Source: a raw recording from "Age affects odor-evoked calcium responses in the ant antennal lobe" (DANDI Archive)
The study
The authors image calcium in the antennal lobe of living clonal raider ants (Ooceraea biroi) to ask whether odour coding differs between young, nurse-like workers (about two weeks old) and older, forager-like workers (about two months old). Ants received general odorants, alarm pheromones or paraffin oil solvent.

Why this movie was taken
It is one recording of many in that collection and was not chosen for what it shows. The ant is a 20-day-old worker, in the young group, given 48% ethylpyrazine, a general odorant, triggered from 2.4 to 7.4 s. GCaMP6s in Orco-positive olfactory sensory axons reports calcium in the glomeruli. Right antennal lobe; up is lateral, right is anterior, though the picture may be rotated or mirrored. Top row: mean of 4 planes 25-70 µm deep; bottom row: mean of 4 planes 85-130 µm deep. Left: fluorescence. Right: change from the mean of the first 3 volumes (dark grey none, brighter a rise, black a fall). 40 volumes, 1.21 s apart, 0-47.18 s; pixels 0.385 µm. Only 8 of 33 planes are used, so some glomeruli are missed. Planes are aligned in x and y only: depth shifts can cause flicker or bright and dark mottling, and bleaching can cause slow dimming.

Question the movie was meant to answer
Does calcium in the glomeruli change around the odour stimulus, and if so where, when and for how long?

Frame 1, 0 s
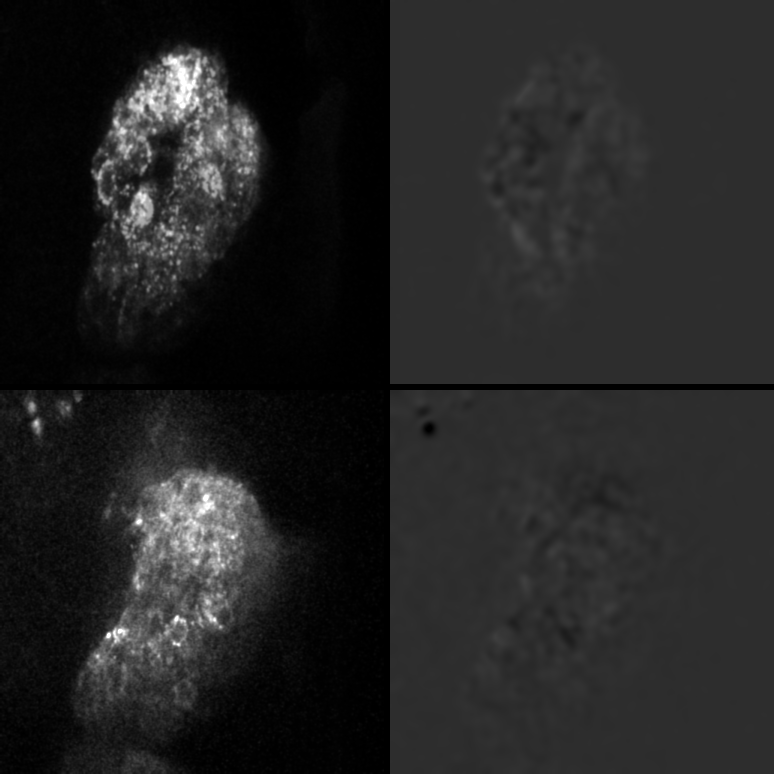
The antennal lobe is at rest, with its sensory axons waiting for an odour due at 2.4 s. These axons come from olfactory neurons in the antenna. In ants generally, neurons expressing the same odorant receptor are thought to converge on one glomerulus, where they synapse onto projection neurons and local interneurons; the clonal raider ant has about 500 glomeruli. An odorant opens channels formed by a receptor and its co-receptor Orco, spikes travel to the axon terminals, and calcium enters to trigger transmitter release. GCaMP6s is in the sensory axons, so it reports this input rather than the output of the lobe. The test is which glomeruli ethylpyrazine recruits in this young worker, and for how long.

Resting GCaMP6s already outlines the axon terminals: the shallow planes hold two compact, bright glomeruli and several ringed ones, around a dark core that probably lacks labelled axons. Deeper glomeruli blend together, with a few visible as rings. Resting brightness may reflect dense axons or high expression as much as calcium. The change maps show only faint mottling and no glomerulus-shaped rise, as expected because this volume helps define the baseline. The dark spot in the deep map lies outside the lobe, so it is not glomerular activity.

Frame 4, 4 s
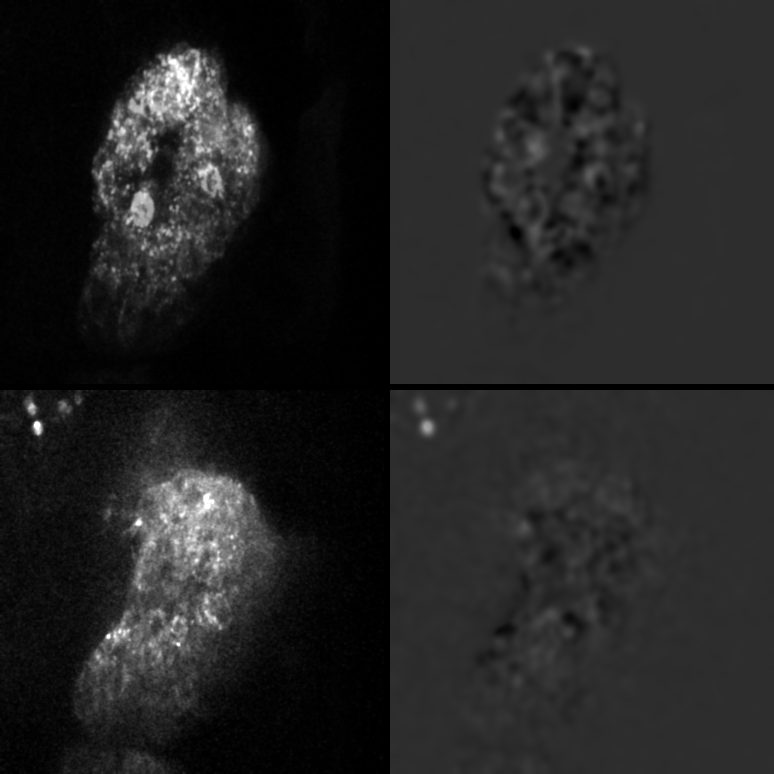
The lobe shows no clear odour response about 1.2 s after the ethylpyrazine trigger. Sensory axons responding together should raise calcium across a whole glomerulus, but the shallow map instead mixes small rises and falls across the lobe. Much of this mottling was present before the trigger. The ringed glomeruli at one edge have lost their clear outlines, while the two compact glomeruli look more sharply filled or ringed. Tissue moving slightly in depth would explain this better than calcium change, because it brings different parts of each terminal shell into the imaged planes.

A patch beside the dark core is the best candidate for a rise, but it was dim one volume before the trigger and had already brightened in the volume starting at about 2.4 s, so motion may explain it. The deep glomeruli show only faint mottling. The spots outside the lobe have brightened steadily since 0 s, so that change also began before the odour. Odour travel and slow GCaMP6s could still be delaying a response.

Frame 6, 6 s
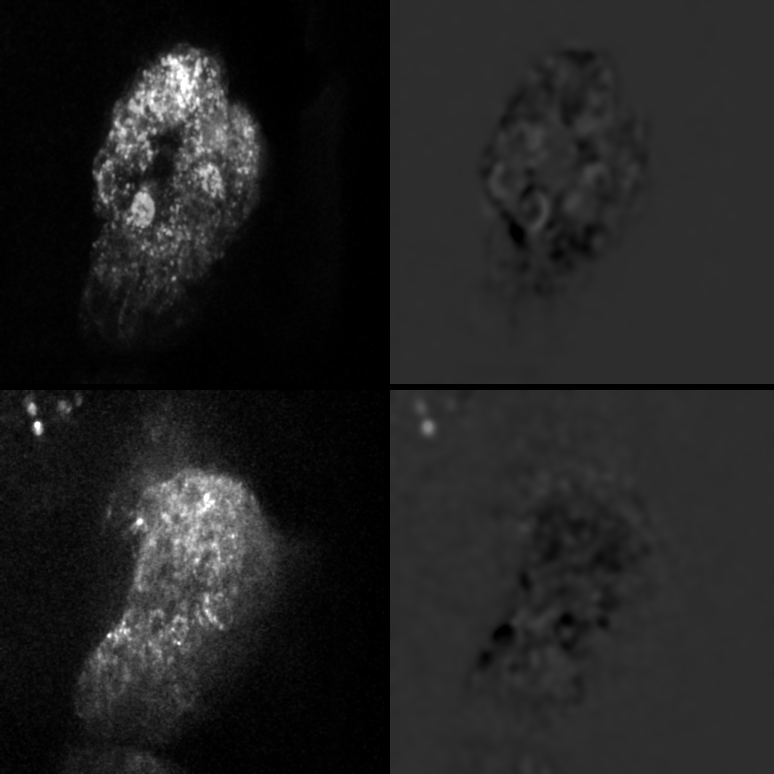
The lobe may be starting to respond 3.6 s after the ethylpyrazine trigger, with the stimulus still on. Sensory terminals in a small, dim patch brighten by about 10% over the two volumes before. This patch lies between the lobe's edge and the compact glomerulus across the dark core from the earlier candidate. One step this small could still be movement. In a second ethylpyrazine trial on this ant the same place begins to rise in the same volume, and in two other ants the first rises also appear by about 6 s. The delay probably includes odour travel to the antenna.

The earlier candidate beside the dark core is still raised at about 5 s but fades by 6 s, which weakens it. The thin arc around the other compact glomerulus has a darker interior, so its terminals have not brightened as a unit.

Elsewhere falls outweigh rises. In the deep planes, a few compact dark spots along one edge and around a ringed glomerulus have deepened since 4 s. In flies, local interneurons release GABA onto sensory terminals and curb their responses (PMC4994068), so inhibition is possible. However, the falls do not fill whole glomeruli and some were already present at 4 s, so depth drift, perhaps with some bleaching, is more likely.

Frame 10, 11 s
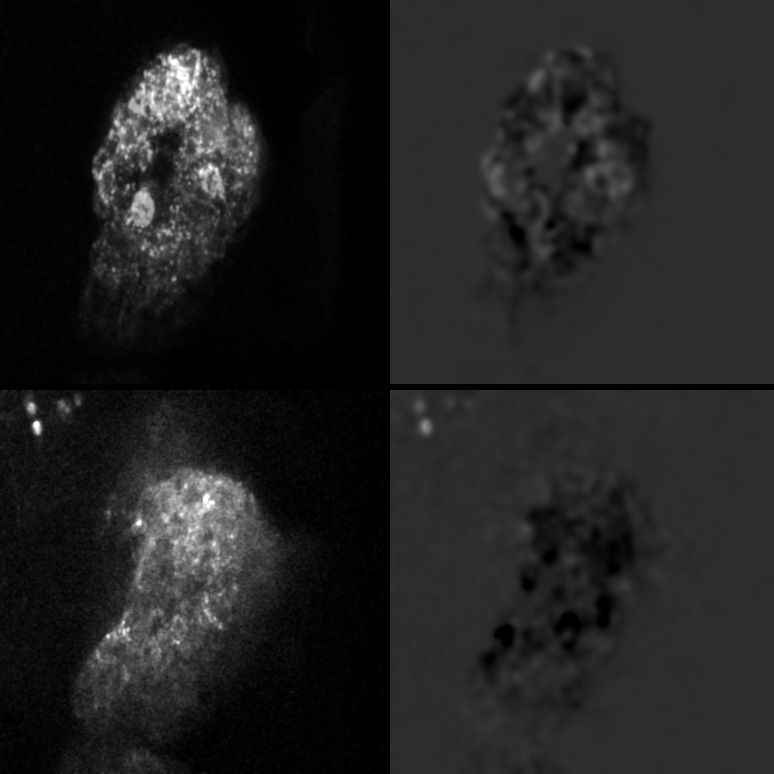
Sensory axons at one site have now probably responded to ethylpyrazine. The dim terminals between the second compact glomerulus and the lobe's edge kept brightening while the odour was on. They peaked about 35% above their level just before the rise at 9.7 s, about 2 s after the trigger ended, and remain high at 11 s. The rise spans roughly 5-10 µm, about the size of a small glomerulus, and fills most of it without any sideways shift. A second ethylpyrazine trial on this ant shows a rise in the same place starting in the same volume, although that brain then shifts in depth. The site also brightened briefly by about 20% to ethanol, so its axons may not be selective for ethylpyrazine, or may share a response to the air pulse.

The compact glomerulus itself brightens only along its rim while its centre stays dim, so depth movement explains that part better. A ringed glomerulus at the opposite edge brightens from about 8.5 s. It is a weaker candidate because its outline was already changing.

In the deep planes, the dark spots have multiplied and deepened steadily across odour offset. Lasting presynaptic inhibition remains possible. However, the falls began early and keep growing without a change of pace at offset, so progressive depth drift, perhaps with bleaching, is more likely.

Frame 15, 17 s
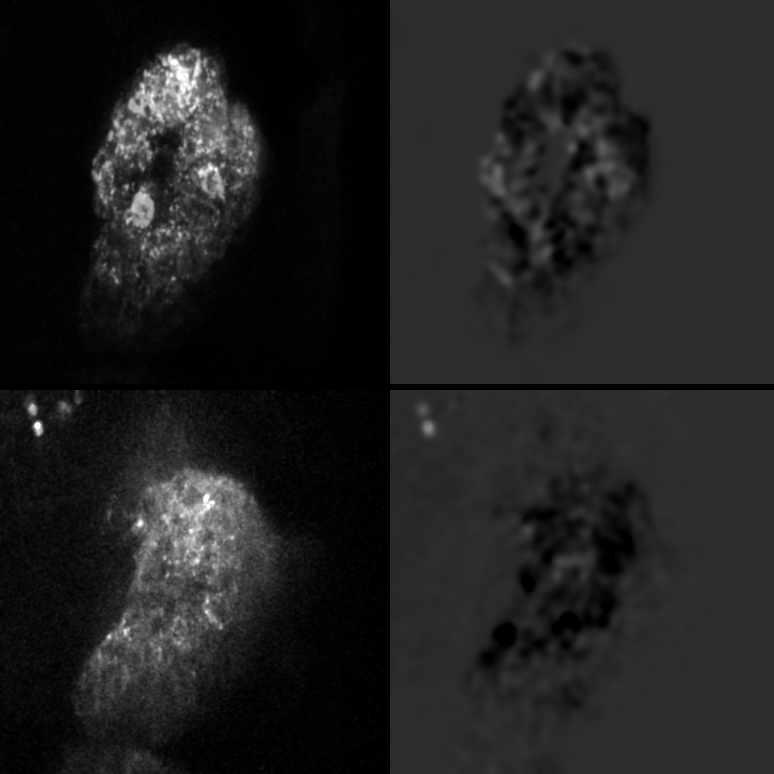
The responding axons beside the second compact glomerulus are still active, or still calcium-loaded, nearly 10 s after the ethylpyrazine trigger ended. Their signal has eased from its 35% peak to about 25% at 17 s. GCaMP6s itself decays faster than this: after single spikes in mouse sensory neurons its time constant is about 0.7 s (PMC5898788). Continued firing, lingering odour or slow calcium clearance would be needed. In fly olfactory axons a 5 s odour can raise calcium for tens of seconds, partly through release from internal stores (PMC3226658), so a slow tail is plausible here. The ringed glomerulus at the opposite edge is also past its strongest point, reached by 12-15 s. The bright rim of the compact glomerulus does not decay, which fits a changed sampling depth.

The deep falls persist, with several merging along the lobe's edges. A faint pale patch between them, present from about 12 s, has widened into a band by 17 s. Prolonged presynaptic inhibition is not excluded, but the patchy pattern fits drift plus some bleaching better. The spots outside the lobe, by now fading, drop almost to baseline at 16 s and return at 17 s. That abrupt flicker probably reflects movement in depth, so the small streak near the shallow lobe's dim end, strongest at 17 s, is weak evidence of activity.

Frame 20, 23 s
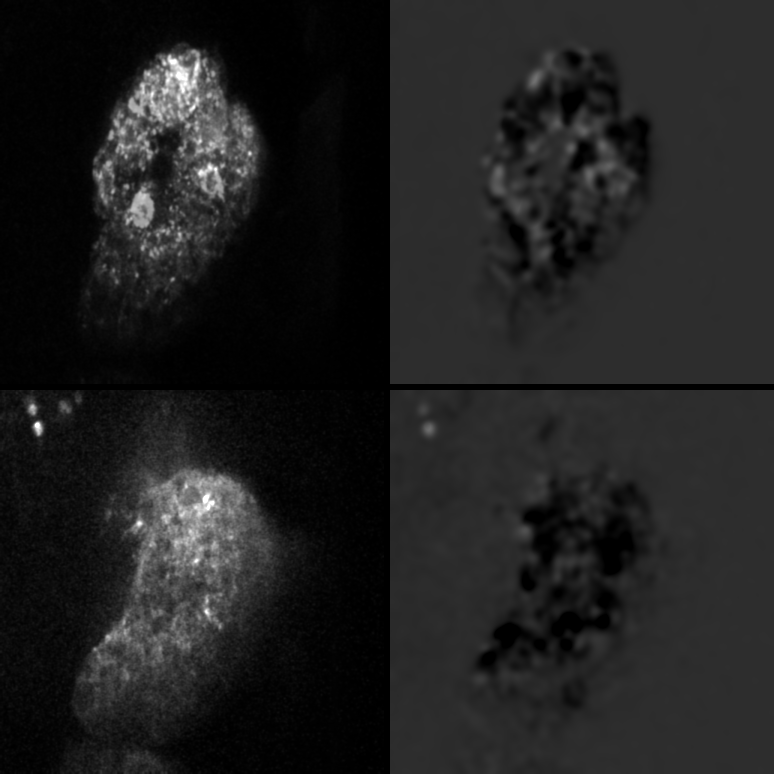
The probable ethylpyrazine response beside the second compact glomerulus holds at about 20-27% from 18 to 23 s, almost 16 s after the trigger ended. Such a plateau suggests that its axons still receive odour, still fire or clear calcium slowly, although a change in sampling depth may contribute. The ringed glomerulus at the opposite edge has weakened since 17 s. The compact glomerulus keeps its raised rim and dark centre, so it is not active as a unit.

The deepest shallow falls ease at 18 s, deepen sharply at 19 s and ease partly at 21 s, often across many glomeruli together. Reversals within one or two volumes fit movement in depth better than sustained presynaptic inhibition. The streak near the dim end fades after 18 s, so it was probably not a lasting response.

In the deep planes, the falls join into broader patches and the pale band between them weakens by 23 s. Some bright terminals along the edge lose definition, while a ringed glomerulus at the opposite end becomes clearer. This suggests that different parts of the terminals are being sampled, with bleaching possibly adding to the dimming, though some inhibition cannot be excluded.

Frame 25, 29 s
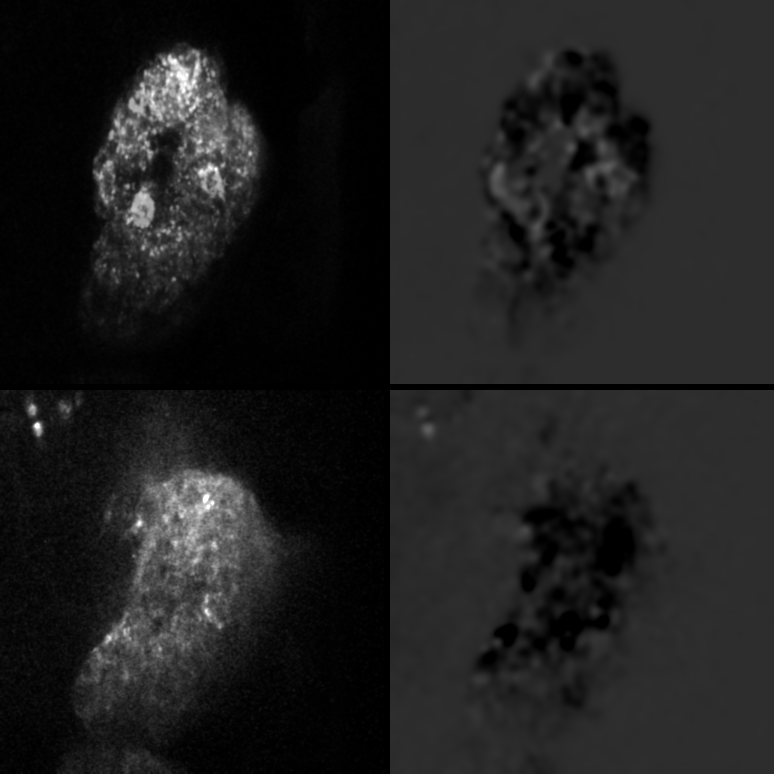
The probable ethylpyrazine response is slowly fading about 22 s after the trigger ended. The axons beside the second compact glomerulus fall from about 27% at 23 s to 17% at 29 s, dipping and rebounding once on the way. The ringed glomerulus at the opposite edge is back near or below its pre-odour level, so its rise, if it was odour input, lasted less long. No new site has joined them.

Over this decline lies a shared fluctuation: the deepest shallow falls ease at 24-25 s and deepen again by 28-29 s, while the compact glomerulus's raised rim weakens and recovers over the same volumes. Calcium draining from axons would decay one way, so this reversal suggests the brain moving in depth. Body movement or haemolymph pumping could probably drive it, though volumes 1.21 s apart sample it too coarsely to tell.

The other compact glomerulus gains a more complete bright outline at 24-25 s that persists as an arc, but its interior does not rise, so its terminals are not firing as a unit. The spots outside the lobe again drop abruptly, at 28 s, and partly return. The deep falls persist, with the patch along one edge merging further. That lasting loss fits drift plus bleaching, though prolonged presynaptic inhibition is not excluded.

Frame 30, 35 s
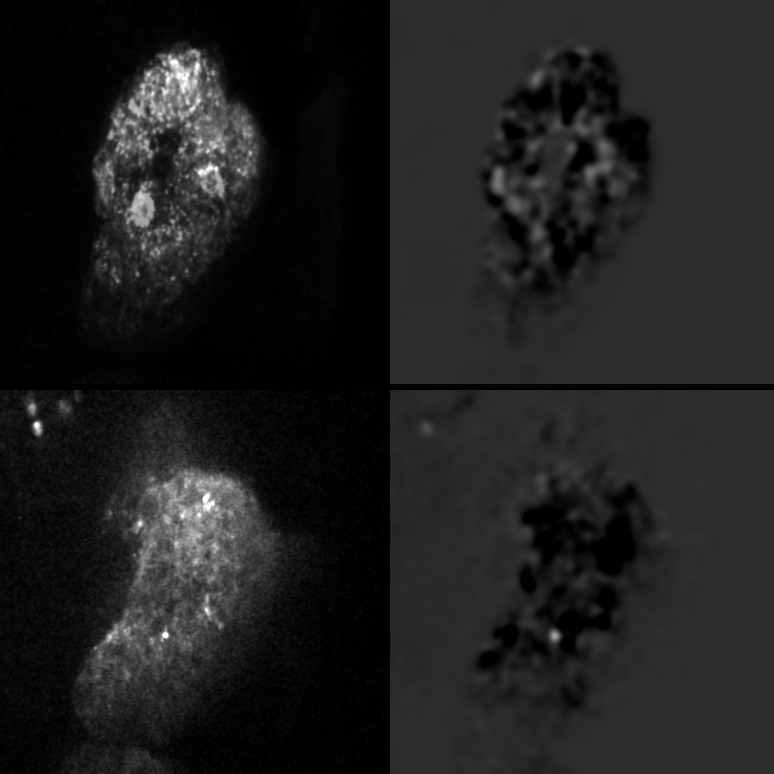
The probable ethylpyrazine response is largely over about 28 s after the trigger ended. The axons beside the second compact glomerulus have fallen within about 10% of their pre-response level by 34-35 s. Some of this drop is shared with the whole lobe, which has dimmed by roughly 12%, so a weaker calcium rise may remain.

A small local signal then appears in the deep planes: a bright point emerges abruptly at about 33 s among the persistent falls and is stronger at 35 s. It is only 2-3 µm across, too small for a glomerulus whose axons fire together. It could be calcium rising in a single axon swelling, perhaps from spontaneous firing, but a bright swelling drifting into the imaged planes would look the same.

Elsewhere, the terminals seem to be sampled at changing depths: a ringed glomerulus at the shallow lobe's edge loses its outline while the compact glomerulus's rim stays raised in patches. The spots outside the lobe drop between 31 and 33 s and stay lower. The deep falls have not recovered, which still fits drift plus bleaching better than odour-evoked inhibition. Similar broad falls develop in a recording of this ant given ethanol, so they are not special to ethylpyrazine.

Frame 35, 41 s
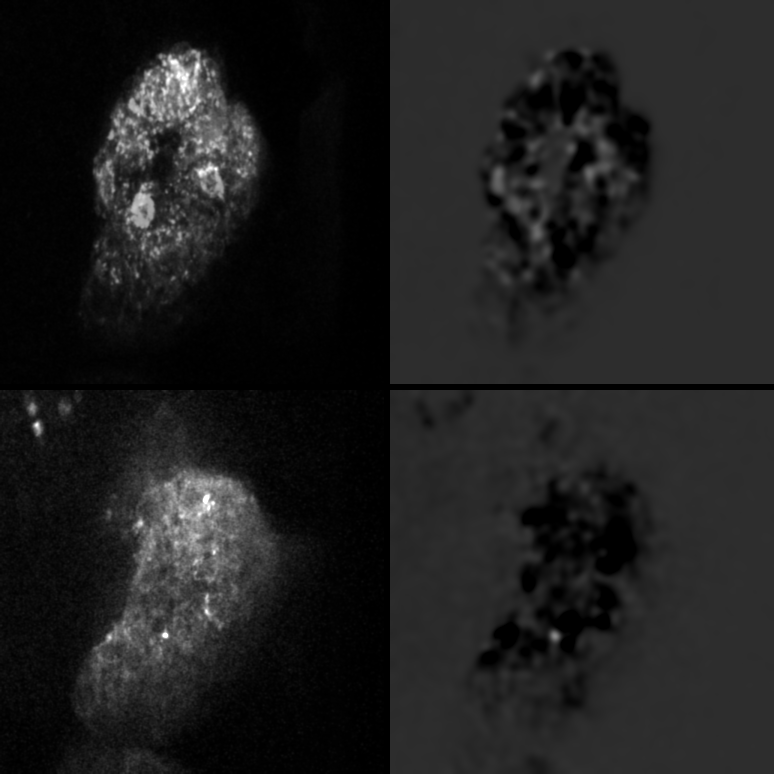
The sensory axons show no new response almost 34 s after the ethylpyrazine trigger ended, and the site beside the second compact glomerulus stays close to its pre-response level. Because the whole lobe has dimmed, some calcium rise there could still be masked.

The deep point that emerged at about 33 s is brightest at 36-39 s and is still there at 41 s, slightly weaker and no wider. A brief burst in one axon swelling should have faded within a few seconds as calcium cleared and GCaMP6s decayed, so this persistence favours a bright structure shifted into the imaged planes, although continued firing in that axon is possible.

The raised rim of the compact glomerulus and the shallow and deep falls keep nearly the same pattern, varying only slightly in strength. This suggests the tissue is now sampled at a depth different from baseline, with bleaching perhaps adding to the deep losses. Lasting presynaptic inhibition would also be steady, so it is not excluded. The spots outside the lobe fade to about baseline at 38 s, partly rebound at 39 s and fall below it by 40-41 s, so some movement continues.

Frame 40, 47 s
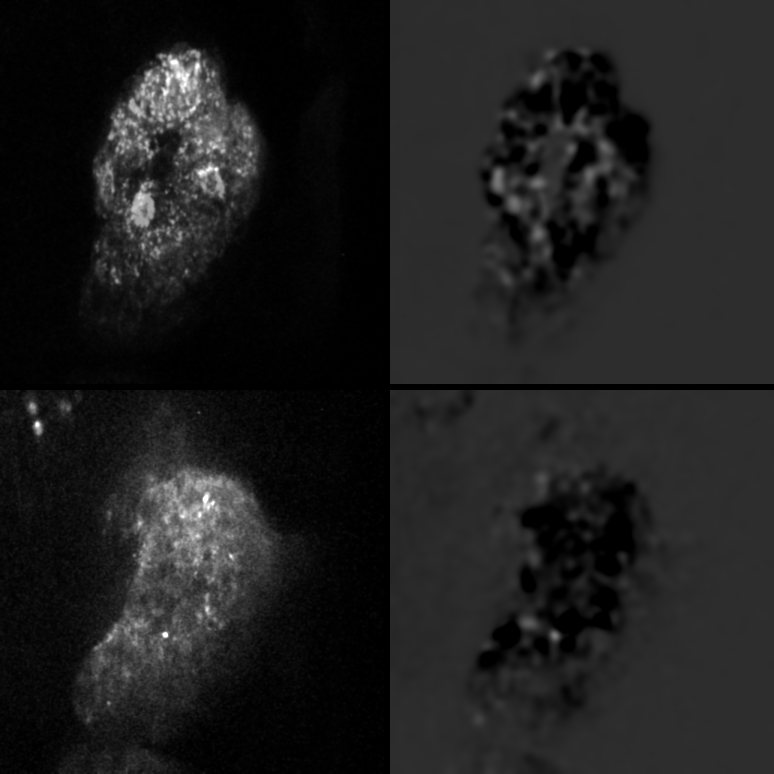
The sensory axons end the recording with no fresh response, about 40 s after the ethylpyrazine trigger ended. The site beside the second compact glomerulus is within a few per cent of its pre-response level, although the shallow lobe as a whole is about 15% dimmer than at the start, so its calcium may not have recovered fully.

In the deep planes, the point dims at 45 s and partly recovers, a pale patch next to it appears at 42 s and stays, and a small rise emerges at the lobe margin by 46-47 s. The falls also spread among the deep glomeruli and deepen in the shallow ones. Rises and losses appearing side by side so long after the odour suggest continuing depth drift, with some bleaching, rather than a new wave of input; spontaneous activity in single axons could still contribute.

One shallow site therefore rose with the odour and then declined over tens of seconds, and a ringed glomerulus at the opposite edge may have done so too. No deep glomerulus did. Other responding glomeruli may lie in unsampled planes, and weak or brief responses, or presynaptic inhibition, could be hidden by the drift.

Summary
In the ant antennal lobe, olfactory sensory axons bring odour input into glomeruli, where they contact projection neurons and local interneurons. GCaMP6s in the Orco-positive axons reports calcium in this input, not the lobe's output.

At rest (0 s) the axon terminals outlined compact and ringed glomeruli around a dark core. During ethylpyrazine (2.4-7.4 s), a small shallow site between one compact glomerulus and the lobe's edge began to brighten at about 6 s. It peaked near 35% above its level just before at 9.7 s, stayed above 20% until about 23 s and was within 10% by 34-35 s. A ringed glomerulus at the opposite edge rose from about 8.5 s, peaked by 12-15 s and was back by about 28 s, but its outline also changed. A patch beside the core, up at about 5 s, began around the trigger and faded by 6 s. Deep falls, visible by 4-6 s, spread and had not recovered by 47 s. A tiny deep point appeared at about 33 s and remained at 47 s. Reversals shared by many glomeruli, together with changing outlines, fit depth movement, probably with bleaching. Presynaptic inhibition remains possible.

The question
Probably yes, at one shallow site. Calcium there rose about 3.6 s after the trigger, outlasted the odour and declined over roughly 25 s. Allowing for the lobe's 12-15% dimming, part of the rise may have persisted to the end. A second ethylpyrazine trial on this ant shows a rise in the same place starting in the same volume, and two other ants show rises by about 6 s, some lasting tens of seconds. Ethanol raised the same site earlier and more briefly, so it is not selective for ethylpyrazine, or it shares a response to the air pulse; no solvent-only trial was compared. Depth movement probably distorts its size and time course. The ringed glomerulus is a weaker second candidate, and no deep glomerulus rose and then declined. The falls are not good evidence of inhibition: similar ones develop with ethanol. Weak, brief or inhibitory responses, and glomeruli in unsampled planes, could have been missed.

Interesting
First, the probable response outlasts the odour by tens of seconds. In flies, a 5 s odour can raise calcium in olfactory axons for 40-90 s, partly from internal stores (PMC3226658). Lingering odour, continued firing or slow calcium clearance could explain it here. I am moderately confident of the response, less of its duration. Measuring odour at the antenna while recording spikes from the sensory neurons, with solvent-only trials, would separate these.

Second, two compact shallow glomeruli stay bright from 0 to 47 s. Their axons may be denser, express more GCaMP6s or hold more resting calcium. I am confident of the brightness, not its cause. A calcium-independent fluorophore in the same axons would help separate these.

Third, some glomeruli look like rings, notably in the deep planes at 0 s. Sensory terminals may occupy an outer shell, leaving the centre to projection neurons or interneurons. I am moderately sure of the rings, less of the arrangement. High-resolution stacks with sensory axons and projection neurons labelled separately would test it.

Fourth, the deep point seen at 35 and 47 s, 2-3 µm across, could be an axon swelling with sustained calcium or a bright structure drifting into view. Its abrupt appearance and persistence make me doubt activity. Faster volumetric imaging with a calcium-independent reference would distinguish these.

